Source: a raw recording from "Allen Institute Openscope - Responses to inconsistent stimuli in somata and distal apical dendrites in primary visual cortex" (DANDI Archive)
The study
Mice were habituated to repeating visual sequences, then shown occasional inconsistent events over several sessions during two-photon imaging of primary visual cortex, in cell bodies or distal apical dendrites of layer 2/3 or layer 5 pyramidal neurons. The collection (50 sessions, 13 mice) was made to compare responses in these compartments and any change with experience.

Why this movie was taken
It is one unselected excerpt, possibly uneventful. Awake head-fixed female (Cux2-CreERT2;Camk2a-tTA;Ai93, 108 days) on a running disc; layer 2/3 distal apical dendrites, 60 µm deep (a few cell bodies possible). GCaMP6f brightens as calcium rises. Left: fluorescence, fixed contrast. Right: dF/F against each pixel's clip median, black 0% to white +48%. Pixels 1.04 µm; 160 frames, 0 to 47.58 s, about 0.3 s each (9 raw frames averaged), motion-corrected by the authors and smoothed, so faster events are blurred. Images A, B, C, D, then grey, 0.3 s each, repeat every 1.5 s from 0 s; mean orientation varies between repeats. An inconsistent image replaces D at 15.9, 17.4, 18.9 and 20.4 s. Running is about 0 except 1 cm/s at 16 to 20 s; pupil 0.44 to 0.79 mm, widest at 16 to 18 s.

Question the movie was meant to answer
Does dendritic calcium change with the image sequence, inconsistent images or the animal's state, and if so where and when?

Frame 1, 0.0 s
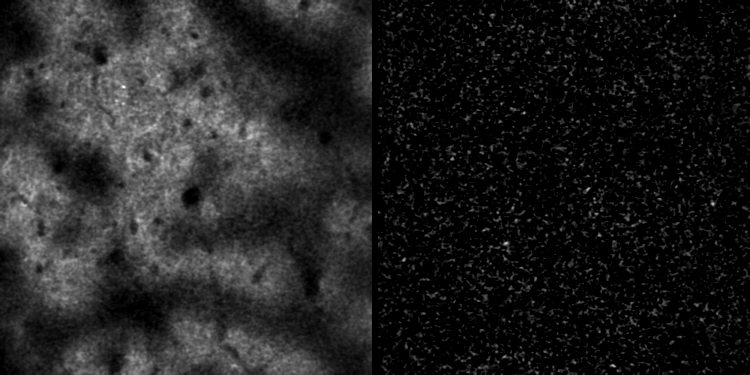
The tissue is layer 1 of visual cortex, where layer 2/3 pyramidal neurons spread their distal apical tufts. The tufts are so densely interwoven that GCaMP6f gives a fine, mottled felt rather than separate branches. The broad dark bands are probably shadows of surface vessels that absorb light, and the small dark holes are probably vessels passing through or unlabelled cell bodies.

From other work, tufts receive feedback from higher cortical areas and higher-order thalamus, while layer 1 and Martinotti interneurons restrain them. Calcium enters through NMDA receptors and voltage-gated channels, during local synaptic input, dendritic spikes or action potentials that travel back from the soma. The experiment asks whether this calcium follows the A-B-C-D sequence, changes when an unexpected image replaces D, or shifts with arousal and running.

At this moment, as the first A image begins and the mouse sits still, the tufts are near their resting calcium. The dF/F map holds only scattered, weak specks, with no continuous branch lit and no region raised together. A few brighter points, including one near the centre of the field, could be spines or short dendritic stretches with a little extra calcium, but one frame cannot separate them from photon noise.

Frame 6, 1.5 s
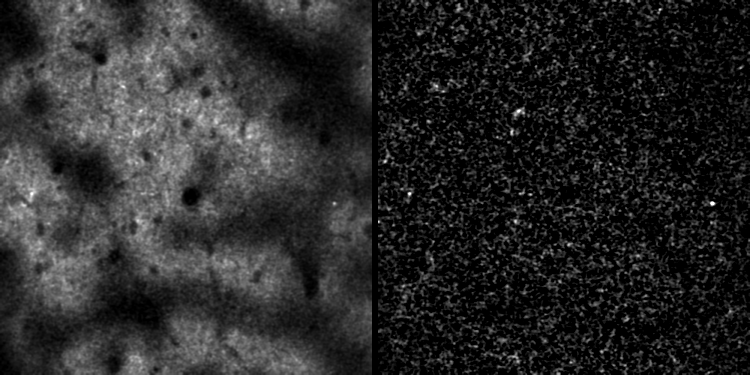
The tufts stay near resting calcium through the first A-B-C-D cycle, then brighten as the grey interval gives way to the second A. The dF/F map is sparse until 0.9 s, denser at 1.2 s and clearly raised across most of the field at 1.5 s. A few compact patches stand out, including a close pair in the upper left-centre tissue that could be one dendrite's neighbouring segments. An isolated point near the right edge is bright in both later frames, so it is less likely to be noise. The central point noted at 0.0 s was gone by 0.3 s, which favours noise.

Synaptic drive from A's onset, perhaps with backpropagating spikes, could open NMDA receptors and calcium channels in many tufts. However, the rise began during grey, and the first A brought no similar increase. Spontaneous input or arousal is equally possible. The small vessels keep their contrast within its usual scatter and the field does not slide, so a focus shift is not needed to explain the rise.

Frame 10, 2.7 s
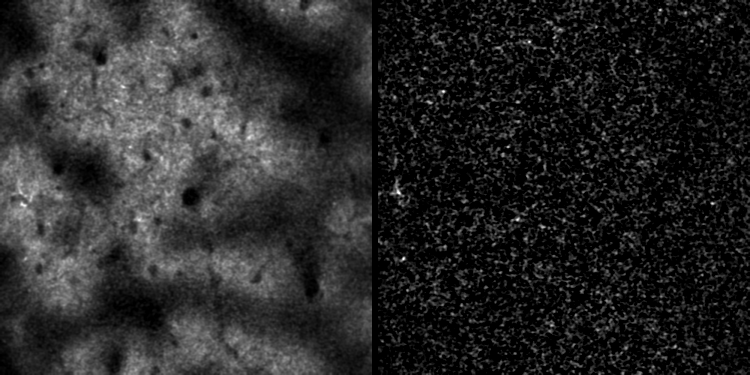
A scattered set of tuft segments raises its calcium during the second cycle, on top of a broad rise that is highest at 2.1 s, during C, and holds through D at 2.4 s. By the 2.7 s grey the broad signal has fallen only about halfway and is still above its opening level. The rise is strongest in the upper-left tissue, as many separate small points, so it probably reflects many spines or short dendritic stretches rather than one whole tuft.

Several sites hold their positions across frames, which favours real calcium over noise. The lower member of the earlier pair strengthens by 1.8 s, stays bright at 2.1 s and fades by 2.4 s, while its partner has already dimmed, so the two need not be one active branch. The right-edge point fades gradually over more than a second, consistent with calcium clearance and GCaMP6f decay. A short, forked dendrite near the left edge begins to fill at 2.4 s, during D, and is clearest at 2.7 s as its surroundings quieten, with a compact site well below it; a local dendritic or backpropagating spike could fill the whole fork.

C in the first cycle evoked no comparable rise, so image drive is possible but unproven; spontaneous input remains possible.

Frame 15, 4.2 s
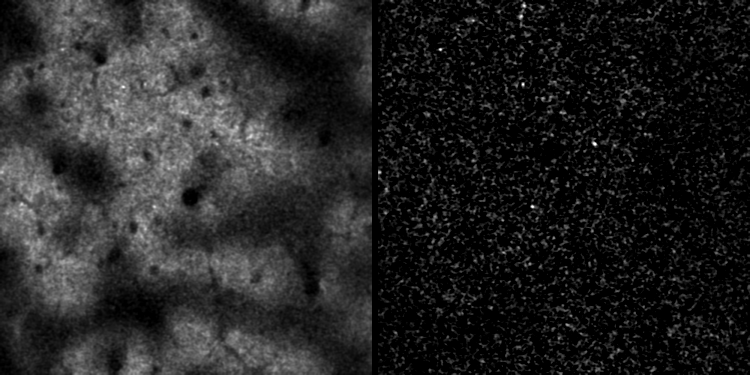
Several dendritic branches in the lower-right tissue fire together at 3.3 s, as B appears. They include a curved process near the right edge, a short thick segment below it and an arc near the bottom, each continuous and bright enough to show in raw fluorescence. Calcium filling whole stretches at once suggests dendritic spikes or backpropagating spikes rather than input to single spines. They may be one neuron's tuft, its links out of plane, but this is a guess.

Most of the long branch and arc dims by 3.6 s, while the short segment loses about half its signal by 3.6 s and more by 3.9 s, as expected from calcium clearance. The rest of the field stays in register and standing structures do not dim, so a momentary focus shift is unlikely. The left-edge segment has gone quiet by 3.0 s.

The diffuse tuft signal also rises broadly at 3.6 s, during C, to about 15% above its level in the first second, and falls by grey at 4.2 s. This is the second cycle running in which it is high at C. A and B brought no such branch activation in earlier cycles, so image drive of the branches remains unproven. One spot beside the large central hole stays raised from 3.0 to 4.2 s, so it is unlikely to be noise.

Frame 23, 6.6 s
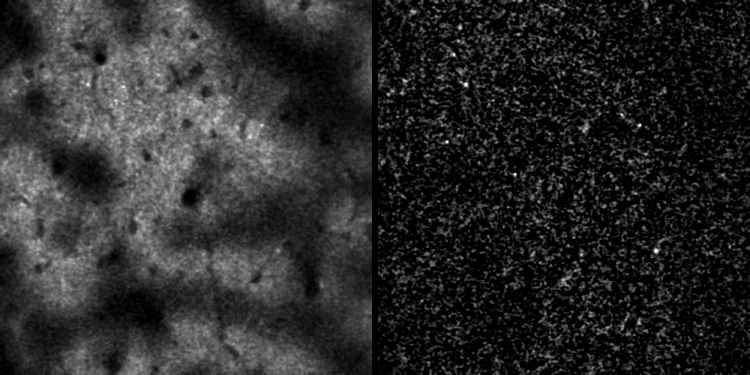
The tufts brighten twice more and fall quiet between: at 5.1 s and again at 6.6 s, each time as C appears, with low signal through D, grey and the following B. Broad rises also coincided with C at 2.1 and 3.6 s, so this fourth repeat strengthens the case for sequence-locked drive. Given calcium and indicator lag, the input could begin during B. The first C lacked a clear rise, and no response to a particular image is proven.

The active sites differ between rises. At 5.1 s several thin, nearly parallel dendritic stretches light up in the upper-left tissue, suggesting spread along branches. At 6.6 s mostly separate points appear there, plus a short streak in the lower tissue, so different dendrites may be recruited on each cycle.

The branches at 5.1 s vanish by 5.4 s. That is quick: in hippocampal dendrites a GCaMP6f transient after five spikes takes roughly 0.3 s to halve (PMC5138832). The transients here were weak, however, so clearance can bring them under the noise, and the vessels show no focus change at that moment. The spot beside the central hole fades after 4.2 s.

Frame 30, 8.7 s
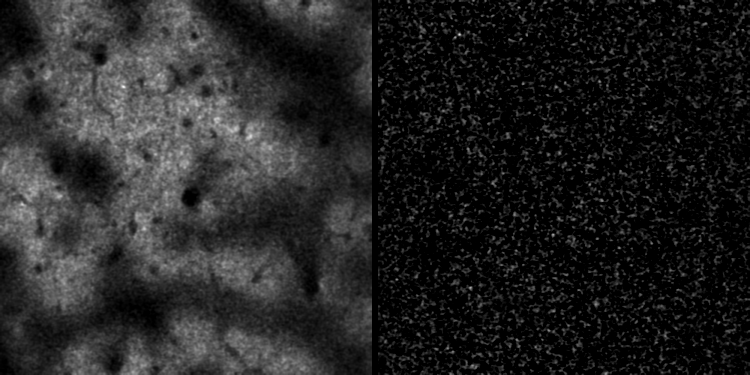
The tufts activate again in the sixth cycle, and some of the same branches take part. At 7.8 s, as B appears, the short thick segment near the right edge and the arc near the bottom refill with calcium, as they did during B at 3.3 s. A long, thin dendrite beside the central hole lights up with them. The repeated pairing makes a focus artefact less likely and fits one neuron's tuft or shared input, with dendritic or backpropagating spikes filling whole stretches. B passed without this activation in the two intervening cycles, so any image drive is unreliable.

The central dendrite is dark and the arc faint by 8.1 s, while the short segment lasts until then and clears by 8.4 s. At 8.1 s, during C, weak signal rises broadly once more, a fifth such coincidence, before D and grey fall quiet.

One point near the central hole stays bright from 6.6 to 7.2 s, probably a spine or short stretch receiving local input.

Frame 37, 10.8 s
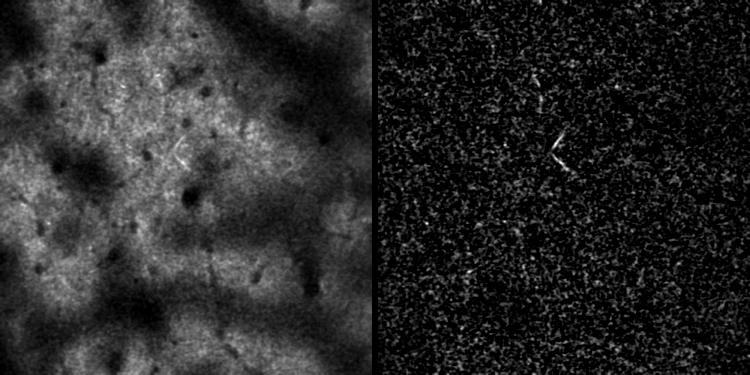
The tufts stay near resting calcium through most of the seventh cycle, then a new dendrite fires at 10.8 s, as B appears in the eighth. Its two thin limbs meet in a V above the central hole and brighten within one frame, clearly enough to show in raw fluorescence, and short segments farther up light up with them. These could be parts of one dendrite dipping out of the plane. Filling along whole stretches again favours a dendritic or backpropagating spike over single-spine input.

This is the third branch activation during B, but the pair active at 3.3 and 7.8 s stays dark, so different neurons probably take part. B passed quietly at 9.3 s, so image drive of the branches remains unreliable. The broad signal is highest at C (9.6 s) in the seventh cycle, as in the five before it within one image, but in the eighth it rises at 10.8 s, before C, so its timing is not fixed. The field stays in register and the small vessels keep their contrast within its usual scatter at 10.8 s, so a focus shift is an unlikely cause.

Isolated points at 10.2 and 10.5 s last one frame each, so they could be brief local input or noise.

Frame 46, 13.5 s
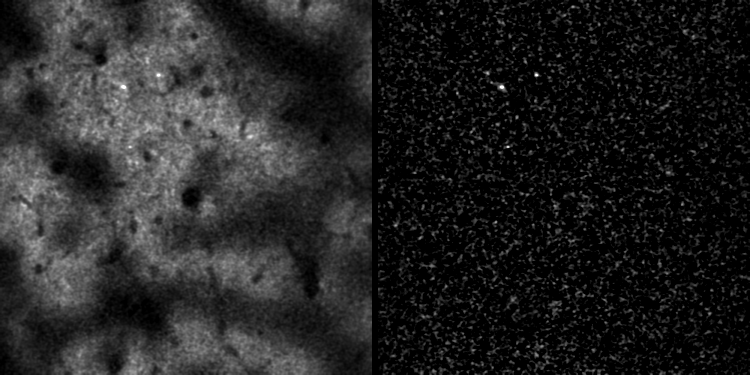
Two dendritic groups fire one after the other late in the ninth cycle. The left-edge fork leads at 12.9 s, during D: both limbs, its stem and the process above fill to about 60% above baseline, and short stretches some tens of micrometres below it and several branches at the lower edge light up in the same frame. It is the fork that was active at 2.4 to 2.7 s, again late in the cycle. Its signal has roughly halved by 13.2 s and is gone by 13.5 s, consistent with calcium clearance.

Three neighbouring sites in the upper-left tissue then fill at 13.2 s, in grey, when the fork is already falling. They stand out in raw fluorescence and rise equally, which hints at one neuron or shared input; they may be short dendritic stretches or branches crossing the plane steeply. As A begins at 13.5 s, two are dimmer but still bright and the third has faded.

The V-shaped dendrite is already quiet by 11.1 s. From 11.4 to 12.6 s activity is limited to small sites and short stretches, under a weak broad rise that lasts from C into D. A response to C or D is possible for the fork, but most cycles passed without one. All this precedes any inconsistent image, so surprise cannot explain it.

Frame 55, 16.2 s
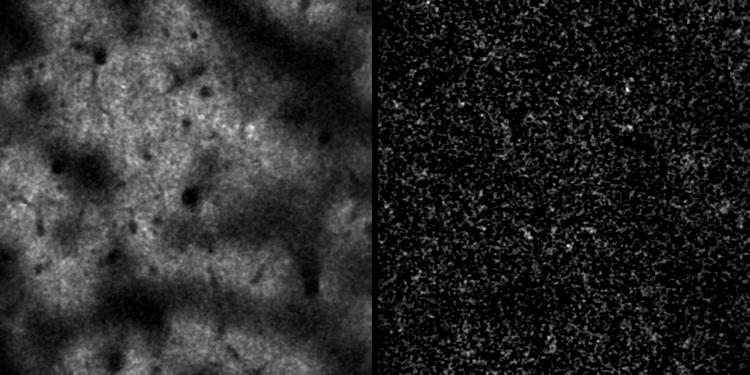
The tufts' broad calcium signal rises at 15.6 s, as C appears, and is still raised in the grey at 16.2 s, after the first inconsistent image. In most earlier cycles it had fallen by grey. Surprise cannot have started a rise that precedes that image, though it could have prolonged it; the rise through D and grey is, however, within the spread of the earlier cycles. Running begins and the pupil widens around now, so arousal, probably through noradrenaline and acetylcholine, is an equal candidate. The field stays in register and the small vessels keep their contrast, so a focus shift is not evident.

Before this, the tufts are mostly quiet. The upper-left sites return to baseline by 13.8 s, but one stays visible in raw fluorescence, so part of its brightness is standing indicator signal rather than raised calcium. A short dendritic stretch in the upper-middle tissue is faintly raised from 14.4 s, clearest at 15.3 s during B and still traceable at 15.6 s, which favours real local input over noise. Short branches at the lower edge brighten at 15.6 s, before the inconsistent image. At 16.2 s only small, scattered sites stand out, with no long branch firing after that image.

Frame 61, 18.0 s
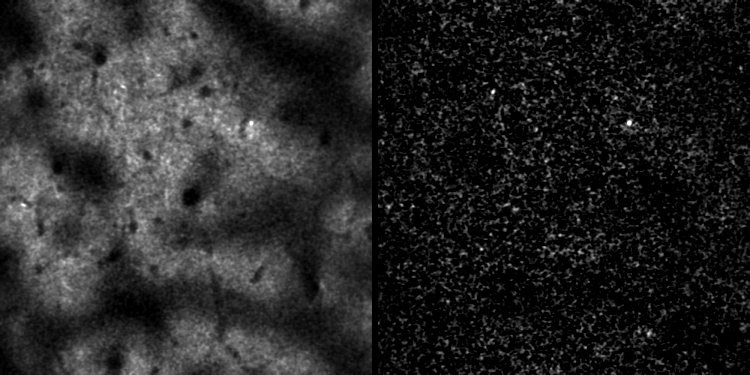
The upper-left trio fires in the second inconsistent cycle, before the replacement image. Its three sites begin filling at 16.5 s during A, are strongest at 17.1 s during C, and fade from 17.4 s. A dendrite at the left edge with two short limbs lights up with them at 17.1 s. It lies about 15 µm from the fork that fired at 12.9 s, which stays dark, so this is a different branch. The trio's firing during images weakens any link to grey or D's offset. Branches at the lower edge fill at 16.5 to 16.8 s.

When the inconsistent image appears at 17.4 s, long processes brighten in the right and upper-left tissue. More are traceable in grey at 17.7 s, and nearly all vanish by 18.0 s. So many lit branches have been matched only at 3.3 s, when the image was expected. Dendritic spikes driven by surprise or by running-related arousal could do this, and both are present. The loss is quick for GCaMP6f, but the lit branches lie mainly in the upper tissue, the lower tissue is largely unchanged, standing structures do not dim, and the field moves by less than 0.2 µm sideways. Movement of other dendrites into focus is therefore less likely than real calcium. A spot right of centre brightens briefly at 18.0 s.

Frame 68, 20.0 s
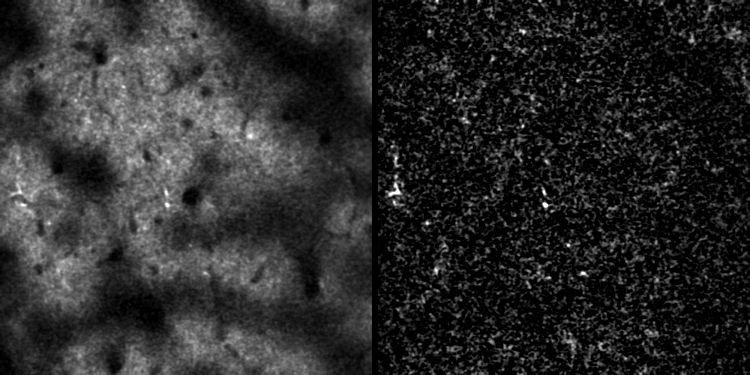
Left-edge dendrites are now the most active part of the tufts, in two bouts around otherwise quiet tissue. Calcium stays low through A, B and C (18.0 to 18.6 s), and the absence of a broad rise at C shows that the C-linked signal can fail. At 18.9 s, during the third inconsistent image, the fork begins to fill together with branches at the lower edge. By 19.2 s, in grey, the neighbouring two-limbed dendrite and a compact site about 60 µm from it are bright as well, so the two left-edge dendrites are separate structures active at once. All are nearly gone by 19.5 s.

At 20.0 s, during C, the fork and the process above it refill without the two-limbed dendrite, along with a short stretch beside the central hole, a site below the fork that also accompanied it at 12.9 s, and a broad rise. Dendritic or backpropagating spikes could fill these stretches together. Surprise could have triggered the first bout, but the fork also fired before any inconsistent image. The upper-left trio stays quiet, so it does not always follow the left-edge dendrites.

The different patterns of the bouts reflect which dendrites took part; there is no sideways movement or loss of vessel contrast to suggest a focus shift.

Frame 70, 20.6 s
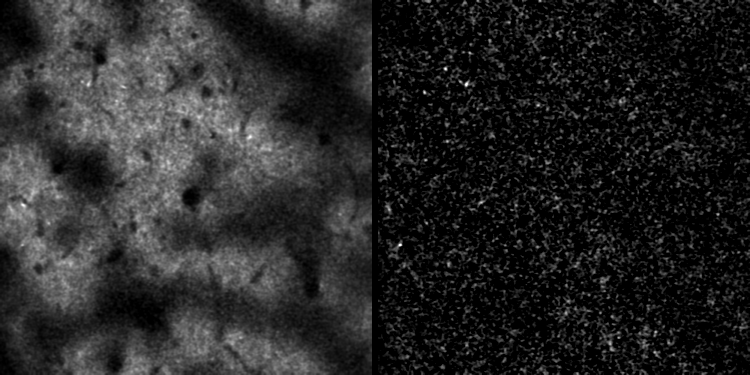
The tufts fall quiet around the fourth inconsistent image, on screen from 20.4 to 20.7 s, with no broad calcium rise and no long branch firing by 20.6 s. The left-edge fork and the stretch beside the central hole are nearly back to baseline by 20.3 s, while the broad signal also subsides. Losing almost all the signal in one frame is quick for GCaMP6f, but the vessels keep their contrast and the field does not slide, so brief spikes followed by rapid clearance from thin dendrites are the likelier explanation.

A few compact upper-left sites brighten at 20.6 s, the strongest also visible in raw fluorescence. They lie some 35 µm from the nearest site of the earlier trio, so they are not its members, and could be spines or short stretches receiving local input. One frame cannot link them to surprise. A delayed response remains possible. So far, the inconsistent images have not evoked a repeatable tuft response.

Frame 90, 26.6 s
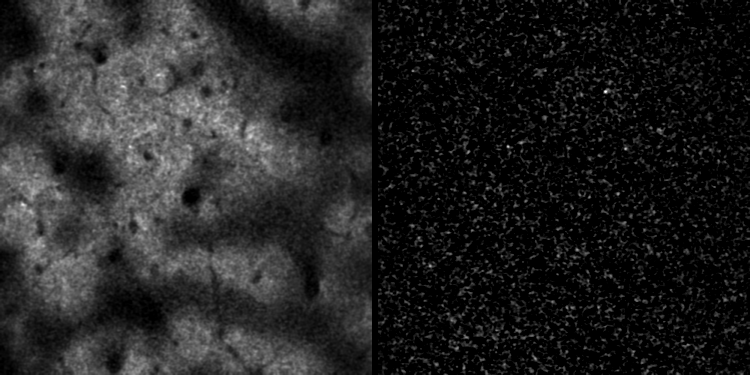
The tufts return to sparse, local activity once the inconsistent images and running end, while a weak broad calcium rise recurs with the sequence. In each of the four regular cycles from 21.0 to 26.6 s it is highest during C (21.5, 23.0, 24.5 and 26.0 s). This matches the C peaks before the inconsistent images and supports weak drive by the sequence, with input possibly arriving during B. Small-vessel contrast and field position do not follow the cycle, so focus movement is an unlikely cause.

At 20.9 s several short stretches in the upper tissue brighten, about half a second after the fourth inconsistent image began. They could be a delayed response, but they last one frame and no earlier inconsistent image recruited the same set. At 24.2 s, during A, a compact site left of the central hole fills strongly. At 24.5 s a short stretch in the lower-right tissue fills; it lies far from the segment active at 3.3 and 7.8 s and is another dendrite. At 25.7 s, during B, a thin segment beyond the large upper-right vessel brightens, also in raw fluorescence, leaving a faint trace at 26.0 s. Local dendritic or backpropagating spikes could explain these.

No lasting response to the inconsistent images is seen.

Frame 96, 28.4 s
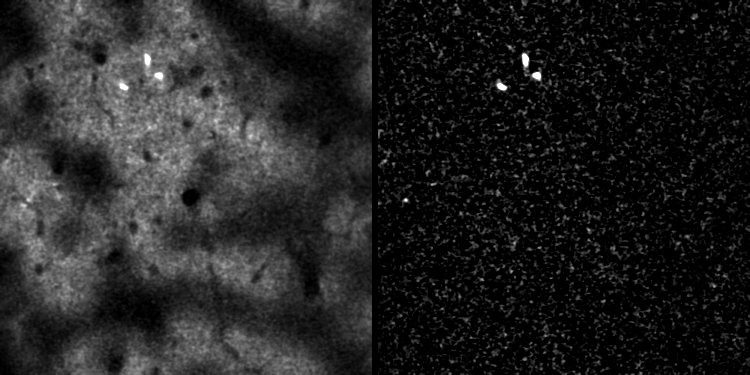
Two dendritic groups fire in sequence after the regular images and stillness have returned, so neither surprise nor running is needed. The left-edge forked dendrite begins filling at 27.5 s, during C. At 27.8 s, during D, it is brightest, joined by the process above it, by the same short stretches below it that accompanied it at 12.9 s, and by others in the upper-left, right and lower tissue as broad calcium peaks. The repeated company fits parts of one tuft or neurons with common input. Most fades by the 28.1 s grey.

The upper-left trio starts as small points at 28.1 s, then reaches its strongest level so far at 28.4 s, as A begins, while the rest is quiet. All three sites rise in place together, favouring a shared burst of dendritic or backpropagating spikes in one neuron or commonly driven cells. They look too broad for single spines, so thicker branches crossing the plane are likelier. The vessels show no focus change.

The trio followed the fork here and at 13.2 s, but fired without it at 16.5 s, and the fork fired at 20.0 s with no trio. This partial pairing favours separate neurons with related input.

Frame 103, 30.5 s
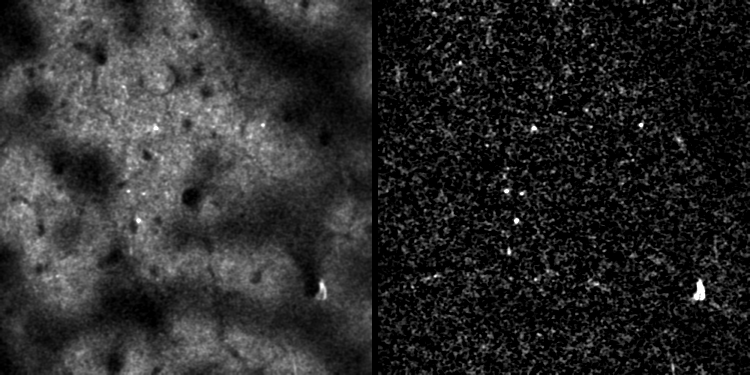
The upper-left trio now clears its calcium while the rest of the tufts rest. Its three sites shrink and dim in step through B, C and D, halving in about half a second and leaving only faint points at 29.3 s. This smooth, shared decay fits calcium extrusion and GCaMP6f unbinding after one common burst, and makes a focus jump an unlikely cause. The weak broad signal rises again at C (29.0 s) and falls during D, while the trio keeps fading, so the two are independent.

Different dendrites then activate. A thin process and two nearby points at the upper edge brighten during B (30.2 s) and fade by 30.5 s. A short thick segment hugging the tip of the lower-right vessel is faint at 30.2 s and more than doubles its brightness during C at 30.5 s. It is not the segment active at 3.3 and 7.8 s, which lies about 30 µm farther toward the field's edge and stays dark. A loose row of compact sites left of the central hole and a broad rise join it. Input tied to B or C is possible, but many cycles passed without this segment firing.

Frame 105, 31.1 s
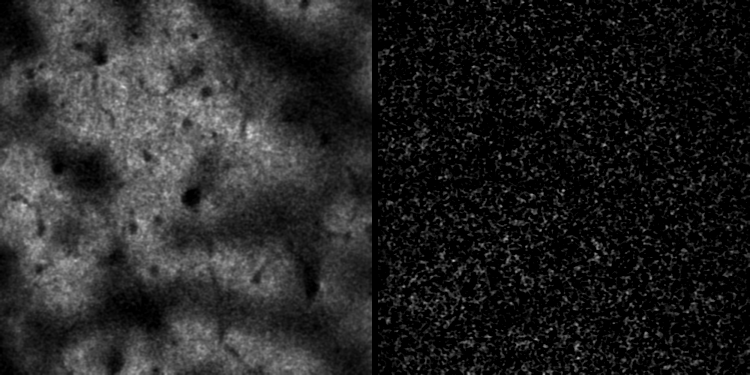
The tufts clear their calcium and return to rest as the cycle moves through D and into grey, with no new branch firing. The short thick segment beside the lower-right vessel keeps only about a quarter of its signal at 30.8 s and is at baseline by 31.1 s. Three compact sites left of the central hole fade in place over the same period, which favours brief shared input, followed by calcium extrusion and GCaMP6f unbinding, over noise.

The first drop is steep for this indicator, but the field stays in register and small vessels keep their contrast, so there is no sign that a focus shift exaggerated it. The segment remains faintly visible beside the vessel at rest, so its baseline brightness is standing indicator signal.

The weak broad signal, raised at C (30.5 s), falls through D and grey, as in many earlier cycles. This is the pattern expected of weak drive by the sequence.

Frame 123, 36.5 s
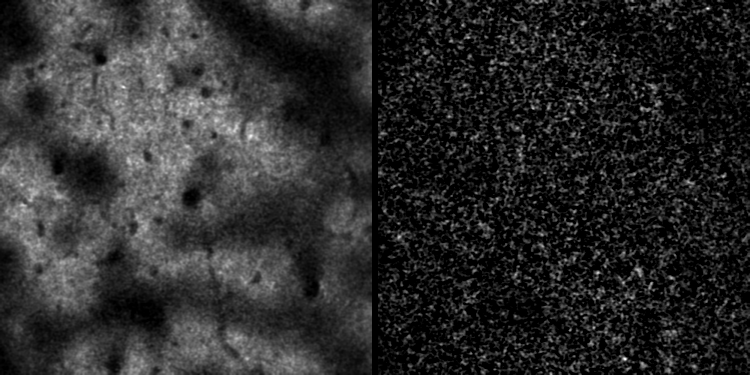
The tufts stay near rest for most of five seconds, then one long dendrite fires at 36.2 s, during B. A continuous process about 100 µm long above the central hole fills at once, with small side points, and is no longer traceable at 36.5 s. Filling of the whole length favours a dendritic or backpropagating spike. Its course overlaps that of the dendrite active at 10.8 s, so the two may share a branch.

Broad calcium then rises to about 6% above its usual level at 36.5 s, during C. Smaller rises also mark C at 32.0 s, but the cycles starting at 33.0 and 34.5 s lack a clear C peak, so sequence drive varies in strength. Small vessels do not change contrast, which argues against a focus shift.

The vessel-side segment that fired at 30.5 s refills more weakly at 33.5 s, again during C, and is dark by 33.8 s, so it is a recurrently active dendrite. A thin stretch in the upper-middle tissue fills at 35.6 s, in grey, and is still traceable at 35.9 s. A short streak in the upper tissue at 32.9 s is similarly transient. None of these follows a surprising image.

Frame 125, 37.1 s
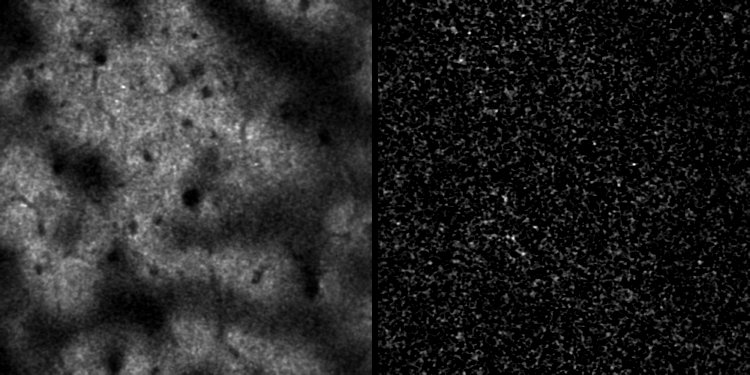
A small group of dendritic stretches left of and below the central hole activates at 36.8 s, as D appears, while the broad calcium rise that began at C persists, now denser in the left half of the tissue. A short streak and a few compact sites light up together there, which suggests shared input or a local dendritic spike. The lower-right sites from C have faded, so they were not the start of a sustained response.

By 37.1 s, in grey, the broad signal falls, as in many earlier cycles. The same neighbourhood still holds an oblique row of points and a short stretch, but these lie beside the earlier sites rather than on them. The holes have not moved, and vessel contrast stays within its usual scatter, so different branches were probably active in turn. These points are therefore not clear evidence of slow calcium clearance at one site.

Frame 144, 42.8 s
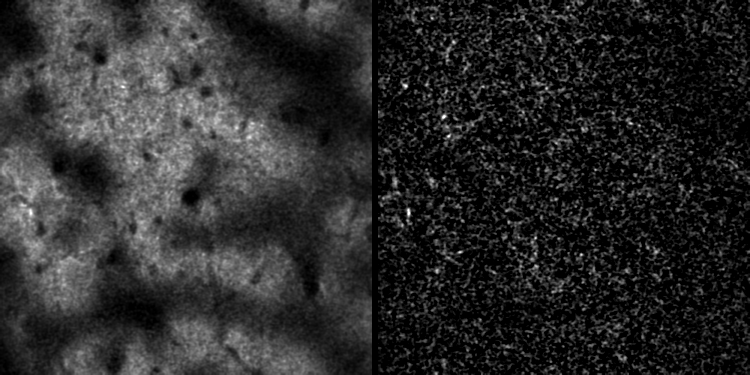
The two-limbed dendrite at the left edge fires almost alone at 38.0 s, during C, together with a compact site about 60 µm below it, both bright in raw fluorescence. The neighbouring fork stays dark. The same pair of sites was active at 19.2 s, and the compact site already starts to fill at 37.7 s. Both dim at 38.3 s and brighten again at 38.6 s, in grey, so this dendrite fires twice within a second before a faint trace remains at 38.9 s. Such focal, repeated filling favours dendritic or backpropagating spikes in one neuron over a focus shift or arousal.

Short stretches beside and below the central hole are active at 40.1 s, in grey, and gone by 41.0 s. At 41.3 s, during D, a few compact sites and a short stretch in the upper-left and upper-middle tissue fill for one frame. At 42.8 s, during D, calcium is broadly raised, having begun to climb at C, most in the left half, with compact upper-left sites, a short segment just below the fork and a first faint signal in the fork itself. Sequence drive is possible; vessel contrast gives no sign of a focus shift.

